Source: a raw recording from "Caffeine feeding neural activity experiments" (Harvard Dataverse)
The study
Five starved, tethered female Drosophila were imaged in 4-min trials before, during and after drinking sucrose alone or sucrose with low or high caffeine, to follow activity of axons linking brain and nerve cord.

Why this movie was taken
An unfed control trial of a fly later given high caffeine (40 mg/ml), starting 23 min before its feeding trial; starved 21-23 h, no stimulus listed. It is one of several repeated trials of this fly. All neurons express GCaMP6f and tdTomato. Top left: two-photon cross-section of the cervical connective, green GCaMP6f (calcium), magenta tdTomato (anatomy), not motion-corrected; dorsal probably up, paired giant fibres at the dorsal midline; 0.48 µm/px across. Top right: GCaMP dF/F from a motion-corrected stack, black 0 or less, blue 40%, red 100%, orange 200%, yellow 300%, white 400% or more, relative to this trial's dim frames; residual motion can mimic signal, mainly at edges. Bottom: synchronised side view on an air-supported ball, head right, scale unknown. 243 frames, 0.986 s each, 0-239.5 s; each averages 16 scans, and the side view is averaged likewise, so moving legs or ball blur and steps are not resolved.

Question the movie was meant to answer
How do calcium signals in the connective vary in space and time in an unfed fly, and how do they relate to its visible behaviour?

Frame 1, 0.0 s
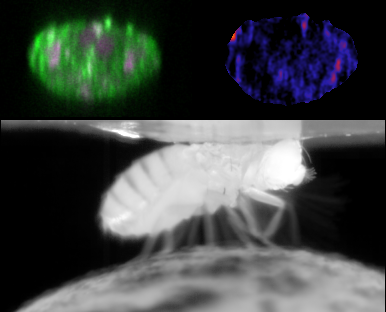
The cervical connective is the neck cable through which the brain and ventral nerve cord communicate, and here it is cut in cross-section, so each small profile is an axon or bundle. Descending axons carry commands to circuits driving legs and other effectors, while ascending axons report movement and body state to the brain. Spiking opens voltage-gated calcium channels, and GCaMP6f brightens as calcium enters; tdTomato marks anatomy independently of activity. With every neuron labelled, the two directions cannot be separated by label. Two large, round, GCaMP-poor profiles near the dorsal midline are probably the giant fibres, the fast escape axons.

This unfed trial asks how activity fluctuates with spontaneous behaviour before any caffeine. Hunger is known to promote locomotion in flies, so active bouts would not be surprising.

At the start, most of the connective sits near its dim-frame reference, with modestly raised calcium in scattered axons, mainly along one lateral side and in a narrow dorsal spot. The strongest signal hugs the dorsolateral rim, where residual motion could produce it. The fly is probably moving: several legs are smeared or doubled and the ball's pattern is softened, although one foreleg is held flexed and relatively sharp. Behaviour is thus under way without a connective-wide calcium rise.

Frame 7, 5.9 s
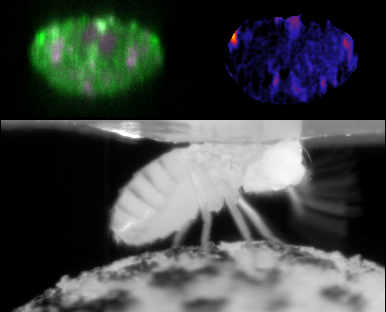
The fly goes from whole-body stepping to holding its stance while moving only its forelegs, and one set of axons falls quiet with the switch. The ball and legs blur most at about 4 s, probably the briskest walking. A paired spot in the interior midline, a narrow dorsal spot and axons along one lateral side are bright then. By 5.9 s the ball's texture is crisp, the middle and hind legs are planted, and the midline pair has dropped from about 45% to 15% dF/F. In other flies, walking is the commonest behaviour reported by both descending and ascending axons in this cable (PMC9605690, PMC10076225), so these could carry either command or feedback.

The forelegs sweep a wide fan ahead of the head, probably rubbing or reaching; grooming is a guess, since contact with the head or the other foreleg is not resolved. Planted rear legs would free the forelegs and steady the body.

A broader dorsal midline patch near the giant fibres appears at 4.9 s as stepping ends. GCaMP rises there more than tdTomato, but the cross-section also changes shape, so motion could contribute. The dorsolateral rim signal persists in both states, so it does not separate them here.

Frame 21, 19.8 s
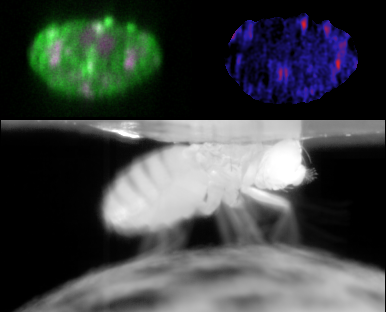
The fly holds its foreleg programme for about 12 s, then switches back to whole-body stepping within about a second. From 5.9 to 17.8 s the middle and hind legs stay planted while the forelegs keep sweeping. At 10.9 s the fan shifts up toward the head, probably a brief change from leg rubbing to head grooming. Strong dorsal-rim signals appear then, but the connective's outline deforms too, so tissue motion is a likely contributor.

The interior midline pair stays dim throughout the sweeping, at about 5-15% dF/F, while a ventral spot on one side repeatedly brightens. In other flies, descending axons active in head grooming lie ventrally (PMC9605690), which fits the grooming guess without proving it. At 14.8-15.8 s a diffuse elevation of about 20% fills much of the interior, but tdTomato is also high, so it may not be calcium. The dorsolateral rim signal fades here, so it is less persistent than it looked.

At 19.8 s the legs and ball smear and the abdomen lifts, with a faint foreleg fan left from the same one-second average. The midline pair returns to about 45%, with dorsal spots and one lateral side. The interior pair is less exposed to edge artefact, and may be axons driving or reporting walking.

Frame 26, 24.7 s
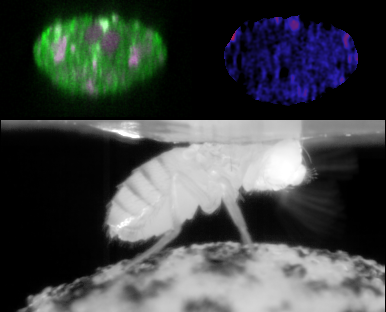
The fly walks in two short bouts split by a near-stop, then returns to planted-leg foreleg movement, and one set of axons follows that pattern. Legs and ball blur through 20.8 s. At 21.8 s the rear legs almost settle and the forelegs start to fan. Stepping resumes at 22.8 s, and by 24.7 s the stance is firm, with the forelegs sweeping from below the head up to its level, probably in grooming.

The paired midline calcium signal and the signal along one lateral side accompany stepping, fall at the near-stop, return more weakly with the second bout and then fade. This repeat strengthens their link to walking. The interior midline streak also loses GCaMP relative to tdTomato, which favours a calcium change, although body movement deforms the connective too. GCaMP6f is fast enough to follow such switches, but one-second averages cannot show whether these axons command walking or report it.

The dorsal midline signal outlasts the near-stop and fades later, so it is less tightly tied to stepping.

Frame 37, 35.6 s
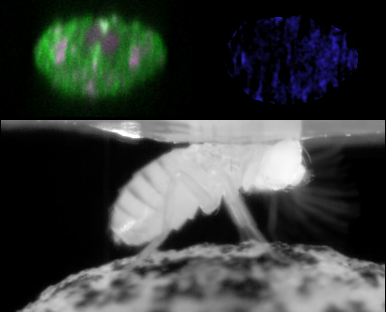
The fly ends its planted-leg foreleg movement with what is probably a proboscis extension, takes two short stepping bouts split by a pause, then returns to foreleg sweeping. At 27.7 s a rounded structure hangs below the head while the legs still stand, and it is still there as stepping begins at 28.7 s. In other work, flies at rest often extend the proboscis spontaneously (PMC10076225). At 31.7 s the ball is crisp, the hind legs stand farther forward and the forelegs fan. Stepping blurs the ball again at 33.6 s, and by 35.6 s the rear legs are largely set and the forelegs sweep widely. This alternation without a listed stimulus fits internally driven switching, perhaps sharpened by hunger.

The interior midline pair is silent while the proboscis is out. At 28.7 s the raised signal is mostly at the deforming rim, and the pair reappears at 29.7 s, about a second after stepping starts, at about 33% dF/F. At 33.6 s a broad rise on one side nearly hides it. Its link to walking therefore holds, but weakly in such short bouts. Ventral axons brighten at the 31.7 s pause, as during the earlier sweeping, then fade. The connective ends near its dim reference despite vigorous foreleg movement.

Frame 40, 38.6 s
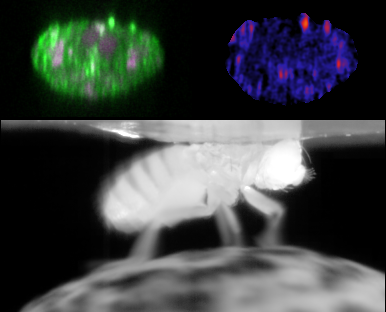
The fly breaks off its foreleg movement and launches into brisk whole-body walking. At 36.6 s the rear legs are still planted and the foreleg fan narrows near head level. By 37.6 s the ball softens slightly while a foreleg fan persists, probably catching the switch within one average. At 38.6 s the ball smears strongly, the legs blur, and the abdomen lifts as the forelegs come down.

Calcium changes in stages. Lateral axons brighten modestly at 36.6 s, before clear stepping, and more of them on both sides by 37.6 s, with a brief ventral spot. This could reflect preparation or the changing foreleg action. With full walking, the paired midline signal returns and two dorsal spots brighten sharply. GCaMP rises there relative to tdTomato, favouring real calcium entry, although the connective shifts and the dorsal spots lie at its edge. The midline pair is much stronger than in the two brief bouts just before, which fits a dependence on the vigour of walking.

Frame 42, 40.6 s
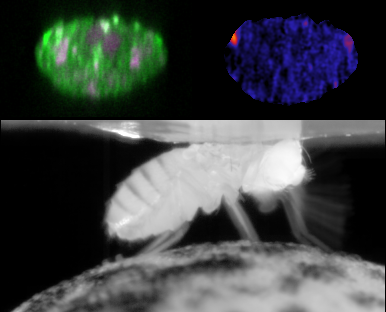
The fly ends its brisk walk after about two seconds and returns to planted-leg foreleg movement. The 39.6 s average probably catches the switch, since it superimposes stepping legs and a moving ball on a faint foreleg fan. By 40.6 s the rear legs are set, the abdomen is lowered and the forelegs sweep ahead of the head.

Calcium in the walking-associated axons falls with the stop. The paired midline signal weakens slightly at 39.6 s while the dorsal spots stay strong, then both largely disappear by 40.6 s. GCaMP6f can clear this quickly once spiking drops, and the interior pair's repeated rise and fall further supports its link to vigorous walking; the dorsal spots remain vulnerable to edge motion.

The dorsolateral rim behaves oppositely: one side brightens as stepping ends and the other rises modestly. Axons engaged by the foreleg programme could explain this, but so could connective deformation as posture changes, especially since this rim signal faded during earlier sustained sweeping.

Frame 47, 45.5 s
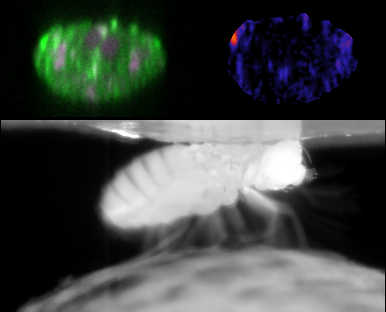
The fly stops its foreleg programme and stands almost still for about two seconds while its proboscis probably extends, then steps, pauses to sweep its forelegs, and steps again. From 41.6 to 42.6 s all visible legs and the ball are crisp, while a rounded structure protrudes below the head, lower at 42.6 s. Flies often extend the proboscis spontaneously at rest (PMC10076225), and hunger could promote it. The ball and legs blur at 43.5 s, the rear legs largely settle as the forelegs fan at 44.5 s, and by 45.5 s brisk stepping lifts the abdomen.

Dorsal midline calcium rises during the quiet stance and fades as stepping starts, so it does not simply report walking. GCaMP gains far more there than tdTomato, which favours calcium over motion. Some ascending neurons do follow trains of proboscis extension in other work (PMC10076225), and rest-related descending axons run near the giant fibres (PMC9605690), so either could contribute.

The midline pair is dark during the stance, weak at 43.5 s and clear by 44.5-45.5 s, about a second behind the first step. The background falls as it rises, and tdTomato drops about 10% by 45.5 s as well, so the imaging plane or tissue probably shifted. The dorsolateral rim brightens with foreleg sweeping but stays bright during stepping, so it is not opposed to walking.

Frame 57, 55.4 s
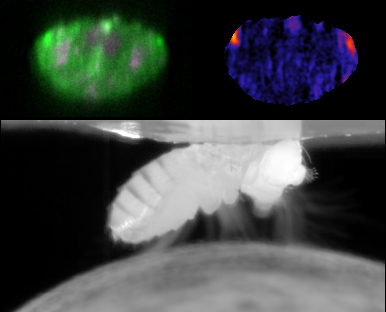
The fly moves from stop-and-go stepping into a longer active spell, then combines leg movement with what is probably proboscis extension. At 46.5 s the ball slows enough to show its texture, and at 47.5 s the forelegs sweep while a blurred structure, probably the proboscis, hangs below the head. By 48.5 s stepping resumes. The legs and ball are blurred in every frame from then through 53.4 s, with a foreleg fan mixed in at 52.5 s. By 55.4 s the abdomen is drawn down, the forelegs fan widely and a rounded structure protrudes below the head, while the ball is still blurred.

The paired midline axons are weakest at 47.5 s, rise with stepping and stay raised through 54.4 s alongside lateral axons, again supporting a walking link. They lose distinction at 55.4 s. Both dips coincide with the probable proboscis, so the mixed action seems to engage these axons less than plain walking. Dorsal midline calcium broadens at 55.4 s, with little change in tdTomato, repeating the earlier pairing without a quiet stance. The faint connective-wide rise is less trustworthy, because the axon profiles blur together, suggesting tissue movement. Both dorsolateral rims grow brighter over this long active spell.

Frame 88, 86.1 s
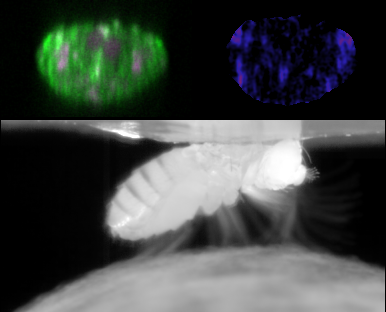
The fly walks briskly with short pauses, and in the pauses its proboscis probably extends. The legs and ball stay blurred from 61.4 to 69.3 s. The stance firms at 70.3-71.3, 75.2 and 80.2-81.2 s, each time with a rounded structure below the head, faint at 75.2 s, and stepping resumes within about a second. A similar structure shows during slower and then faster leg movement at 60.4-61.4 s. By 86.1 s stepping smears legs and ball.

The interior midline pair and lateral axons are raised during walking, at about 25-35% dF/F in the pair, and the pair drops to about 5% or less in all three pauses. It recovers within about two seconds of each restart. At 82.1 s the ball already moves while the proboscis is still out and the pair stays weak. This repetition is the clearest evidence yet for a locomotor link.

Dorsal midline calcium is strong at 60.4-61.4 s with the probable proboscis, but equally strong at 65.3 s without it, and weak in the later pauses. The sharp dorsal spots at 71.3 and 81.2 s come as the cross-section changes shape. The proboscis link is therefore loose.

The interior and rim backgrounds sink slowly across these actions. Both fluorophores fade, so bleaching or drift probably contributes.

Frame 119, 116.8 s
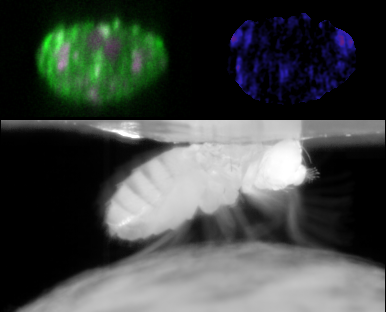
The fly is mostly walking by this stage, with two pauses that run in the same order: the legs plant, the forelegs sweep, then the proboscis probably extends and stepping restarts. Its stance firms at 94.0-95.0 s with forelegs fanning, a rounded structure hangs below the head at 96.0 s, and the ball smears again from 97.0 s. At 104.9 s the forelegs fan once more, and from 105.9 to 107.9 s the legs stand while the probable proboscis blurs as it moves. It is still out as stepping begins at 108.9 s.

The midline pair and lateral axons stay raised through each walk. The pair is already near zero when the forelegs sweep at 95.0 and 104.9 s, so it follows stepping rather than leg movement in general. It returns by 97.0-98.0 s, but at 108.9 s the ball spins while the pair is still dark, and it recovers only by 109.9 s. Indicator lag within one-second averages could explain that, or the first push may differ from walking. This supports their locomotor link, as command, feedback or arousal.

Much of the connective brightens for a second or two at 97.0 and 109.9 s, then subsides while walking continues, with little change in tdTomato. A brief arousal signal is possible, but so is tissue movement. Dorsal midline calcium is only faint at 96.0 s and nearly absent at 105.9-107.9 s, so it does not accompany every extension.

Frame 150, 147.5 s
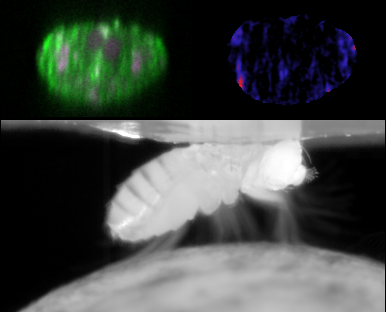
The fly alternates between stepping, foreleg sweeping and probable proboscis extension, and the midline axons are active only for plain stepping. It sweeps its forelegs over a planted stance at 117.8-118.8 s without an evident proboscis, then steps. It pauses at 125.7 s with the proboscis probably out, and again from 139.5 s, when three seconds of foreleg sweeping lead into extension at 142.5-143.5 s. Stepping follows within a second of both extensions.

The midline pair and lateral axons are raised in the walks, for example at 127.7-130.6, 133.6-136.6 and 144.5-147.5 s, and near reference in the pauses. At 126.7 and 132.6 s the ball moves while the proboscis is out, and at 137.6-138.6 s while the forelegs fan strongly, yet the midline pair stays near zero. Ball movement alone is therefore not enough. The axons may need coordinated stepping, or these averages may mix stillness with a late start. Locomotor drive, feedback or arousal would all fit.

Dorsal midline calcium is raised at 126.7 and most clearly at 132.6 s, and nearly absent at 137.6 s when the structure is not evident. GCaMP gains there over tdTomato at 132.6 s, but both rise at 126.7 s, so calcium and movement may each contribute. The sharp dorsal spots at 120.7-121.7 s lie at the edge and look like those at 10.9 s, also with forelegs fanning near the head, so they are less secure.

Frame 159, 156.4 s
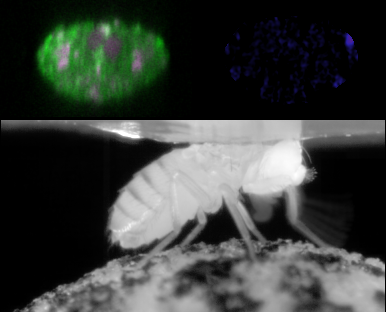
The fly sustains about six seconds of walking, then winds down into a nearly still stance, and calcium falls across much of the connective as it stops. Its legs and the ball stay blurred from 147.5 to 153.4 s, with a slower phase at 150.4 s. The ball slows at 154.4 s, the forelegs fan over a planted stance at 155.4 s, and by 156.4 s the ball is crisp and the visible legs are planted, except for a faint fan that is probably the far foreleg moving.

The interior midline axons stay raised throughout the walk, including the slower phase, and are clearest at 153.4 s. They halve with slowing and are at reference by 155.4 s, when the forelegs still sweep. The streak also loses GCaMP relative to tdTomato, which favours reduced spiking, consistent with locomotor drive, feedback or arousal subsiding. One dorsolateral rim stays raised, so it is not tied to stepping.

A probable proboscis protrudes at 156.4 s, yet dorsal midline calcium stays low, so these axons do not respond to every extension. They may follow only certain phases or strengths of it.

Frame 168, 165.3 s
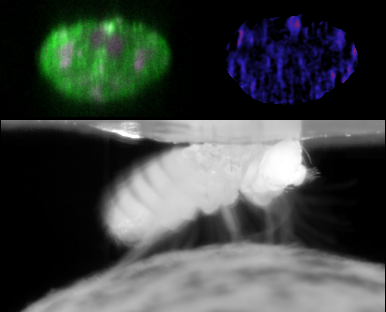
The fly holds its stance until about 158 s while its proboscis probably extends, then launches into sustained, vigorous walking, and the walking-related axons reach their level within about two seconds. From 156.4 to 158.3 s the rear legs are planted and the structure below the head blurs as it moves. From 159.3 s all visible legs and the ball smear.

The interior midline pair rises from nothing to about 10% dF/F at 159.3 s, 16% at 160.3 s and 22% at 161.3 s. Lateral axons on one side go from nothing to about 28% over the same time. Both then level off or fall slightly. The first average probably catches only part of a second of stepping, and GCaMP6f accumulates during steady spiking, so this rise needs no slow recruitment.

A second, wider change comes later. At 164.3 s a rounded structure shows below the head while the legs keep moving, probably the proboscis extended in mid-walk. At 165.3 s much of the cross-section brightens and the dorsal midline jumps to about 45% without a rise in tdTomato there, which favours calcium. The profiles also blur and the abdomen swings, so tissue movement probably contributes to the wide part. The dorsal patch follows this extension by a second, yet was weak during the standing extensions, so that link remains inconsistent.

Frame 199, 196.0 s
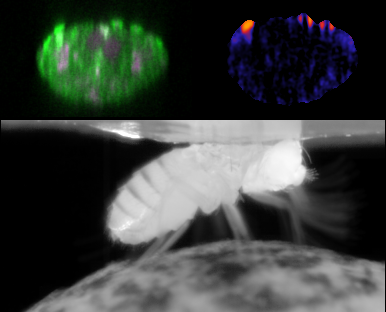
The fly walks on until about 179 s, probably extending its proboscis once without stopping, then stands for five seconds of repeated extension, walks hard again and turns back to foreleg sweeping. The structure below the head appears at 171.2-172.2 s while the ball is moving, and throughout 182.1-186.1 s with all visible legs planted. Stepping restarts at 187.0 s, and from 193.0 s the forelegs fan more.

The midline pair and lateral axons stay raised through the first walk. The pair dips at 171.2 s with the proboscis out, then at 172.2-173.2 s much of the connective brightens before the pair stands out again by 175.2 s. Both groups dim at 180.1 s, and the pair is at zero for the whole stance. On restart it climbs from 7% to 21% dF/F within a second, then holds at about 15-18%, although the ball smears most at 191.0 s. It therefore does not simply encode speed, nor build up within this bout. In other flies, few walking-related descending axons follow speed, and only weakly (PMC9605690).

The dorsal midline patch stays dark through the five-second extension train. Ascending axons known to follow proboscis trains ramp up over several extensions (PMC10076225), so this patch does not behave like them here. At 196.0 s, as stepping slows and the forelegs fan, intense dorsal and dorsolateral spots appear on a jagged rim, as at 10.9 and 120.7 s. Head grooming could tug the neck, so tissue movement probably contributes.

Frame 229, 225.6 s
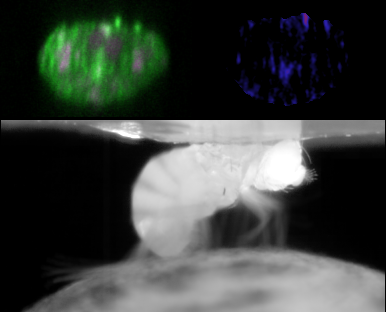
The fly alternates between foreleg sweeping, probable proboscis extension and short steps, then curls its abdomen sharply under itself while its legs move vigorously. The proboscis probably extends at 203.9 and 214.8-215.7 s, each time after foreleg sweeping and just before or as stepping starts. The curl begins at 221.7 s and is complete by 222.7 s, and from 223.7 s a hind-leg fan spreads behind the abdomen. Females bend the abdomen down to lay eggs and groom the ovipositor with the hind legs afterwards (PMC4425497), so an egg-laying-like action, posterior grooming or kicking are all possible, but neither contact nor egg release is visible. Abdominal motor circuits in the nerve cord are probably strongly engaged.

The interior midline pair brightens only in the brief steps, at 205.9, 211.8 and 216.7-217.7 s, and is at reference during foreleg sweeping at 213.8 and 219.7-220.7 s. It is also dark at 215.7 s, when the ball moves but the proboscis is still out. With the curl it rises only gradually, from about 3% at 221.7 s to 20% at 225.6 s, as leg movement grows. The curled posture is therefore not enough to drive it; vigorous leg movement or arousal fits better.

Dorsal midline calcium is modest at 215.7 s with the proboscis, so that inconsistent pairing recurs. The intense rim spots of 196.0 s largely vanish by 200.9 s although the forelegs still sweep, so foreleg activity alone does not sustain them.

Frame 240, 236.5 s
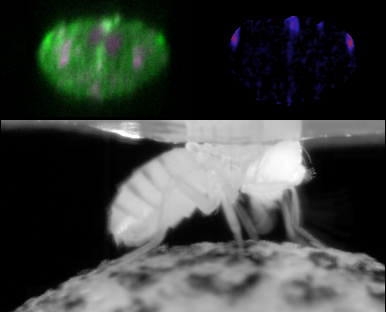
The fly keeps its abdomen curled for another six seconds while its legs keep driving the ball, about nine seconds in all, then uncurls while still stepping and finally stops. Sustained abdominal muscle tone probably maintains the posture, with the tip near the ball through 231.6 s. The abdomen smears as it unbends at 232.6 s and is extended by 234.6 s. At 233.6 s the stepping slackens and a rounded structure, probably the proboscis, shows below the head. No egg appears, so an egg-laying-like action remains a guess.

The interior midline axons are brightest at about 226.6 s, dip at 229.6-230.6 s although the ball still moves, recover by 232.6 s, and remain active after uncurling at 234.6-235.5 s. They fall to near reference at 236.5 s, when the rear legs are planted and the ball is crisp. They therefore track the curl no better than they track leg movement, and leg movement or arousal remains the simpler account.

With that stop, a probable proboscis blurs below the head as dorsal midline calcium broadens, with GCaMP rising more than tdTomato, repeating their inconsistent pairing. Both dorsolateral rims brighten too, but the connective flattens, so tissue motion may contribute.

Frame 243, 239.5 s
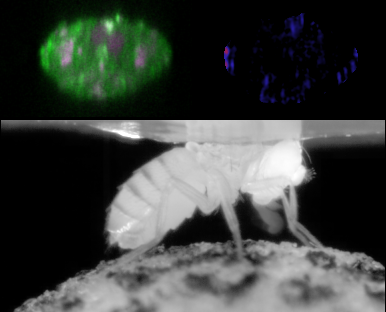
The fly completes its stop and ends the trial standing still while its proboscis probably extends repeatedly. I called the legs planted at 236.5 s, but a faint leg fan ahead of the head shows the last movement then; from 237.5 s the visible legs and ball are crisp. A translucent extended proboscis overlaps a rounded, more retracted mouthpart, faintly at 237.5 s and more clearly afterwards, as expected if each average mixes positions. Hunger could promote this spontaneous action without food.

The interior midline axons fall to near reference and stay there, as expected if locomotor drive, feedback or arousal has subsided. Dorsal midline calcium weakens after 236.5 s but remains modestly raised through the stance, so stepping is not needed to sustain it; proboscis-related activity is possible, given their inconsistent pairing. A few ventral axons brighten slightly. The rim signals move from dorsolateral to lateral as the connective changes shape, so they probably include tissue movement.

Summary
The cervical connective carries descending axons that drive and modulate nerve-cord motor circuits, and ascending axons that report movement and body state. The unfed fly switched actions without a listed stimulus, probably through internal drive that hunger may sharpen. Until about 45 s it alternated short stepping bouts with planted-leg foreleg sweeping, probably grooming (5.9-17.8, 34.6-36.6 s). Later it mixed longer walks (144.5-153.4, 159-179 s) with pauses. From 27.7 s on, most pauses included probable proboscis extension, usually just before stepping resumed. It curled its abdomen while its legs moved (222.7-231.6 s), uncurled, and stood still from 237.5 s.

An interior midline pair and lateral axons gained calcium within one to two seconds of walking and lost it at almost every stop, as spiking-driven entry would predict. They stayed quiet during foreleg sweeping and standing proboscis extension. A ventral spot brightened in some sweeps. Dorsal midline calcium varied separately, sometimes with the proboscis. Edge signals were often higher in walking, but changed with posture too.

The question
Largely yes for walking. Calcium varied locally, over about one to several seconds, and rarely rose across the connective. The best-supported relation is between the midline pair, lateral axons and walking: compare 38.6 with 42.6 s, 153.4 with 155.4 s, and 188.0 with 186.1 s. In the streak, GCaMP followed ball blur (slow trends removed, correlation about 0.8) while tdTomato did not, and a second unfed trial of this fly showed the same pattern. Most exceptions are restarts or mixed actions, when the ball moved while the proboscis was out or the forelegs swept (108.9, 126.7, 132.6, 138.6, 215.7 s). Foreleg sweeping needed no broad rise (35.6, 139.5-141.5 s). Dorsal midline calcium accompanied the probable proboscis at 41.6, 132.6 and 236.5 s but not at 105.9-107.9 or 182.1-186.1 s. GCaMP and tdTomato both faded by about 14% between early and late pauses, so the slow fall in dF/F is probably bleaching or drift. One-second averages, pan-neuronal labelling and residual motion prevent separating command, feedback and arousal. One fly's unfed trials say nothing about caffeine.

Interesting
1. The midline pair fell silent when the ball moved but the proboscis was out (126.7, 132.6, 215.7 s). These axons may need coordinated stepping, or one average may mix stillness with a late start. I am confident of the walking link and unsure of this exception. Full-rate imaging aligned to tracked legs, in ascending and descending neurons separately, would test it.

2. In several pauses the fly swept its forelegs, extended its proboscis without food, then stepped (95-97, 104.9-108.9, 139.5-144.5, 212.8-215.7 s). This could be a linked feeding-search or grooming sequence, or simply what stillness permits. I am fairly sure of the order. Comparing fed flies and silencing proboscis motor neurons would show whether extension gates the next step.

3. The fly held its abdomen curled for about nine seconds while stepping, and curled again for some 40 s in another unfed trial. Grooming, an egg-laying-like action or a response to tethering could explain it. The posture is clear, its purpose unknown. Multi-view video could check leg contact and egg release, and silencing oviposition descending neurons could test that pathway.

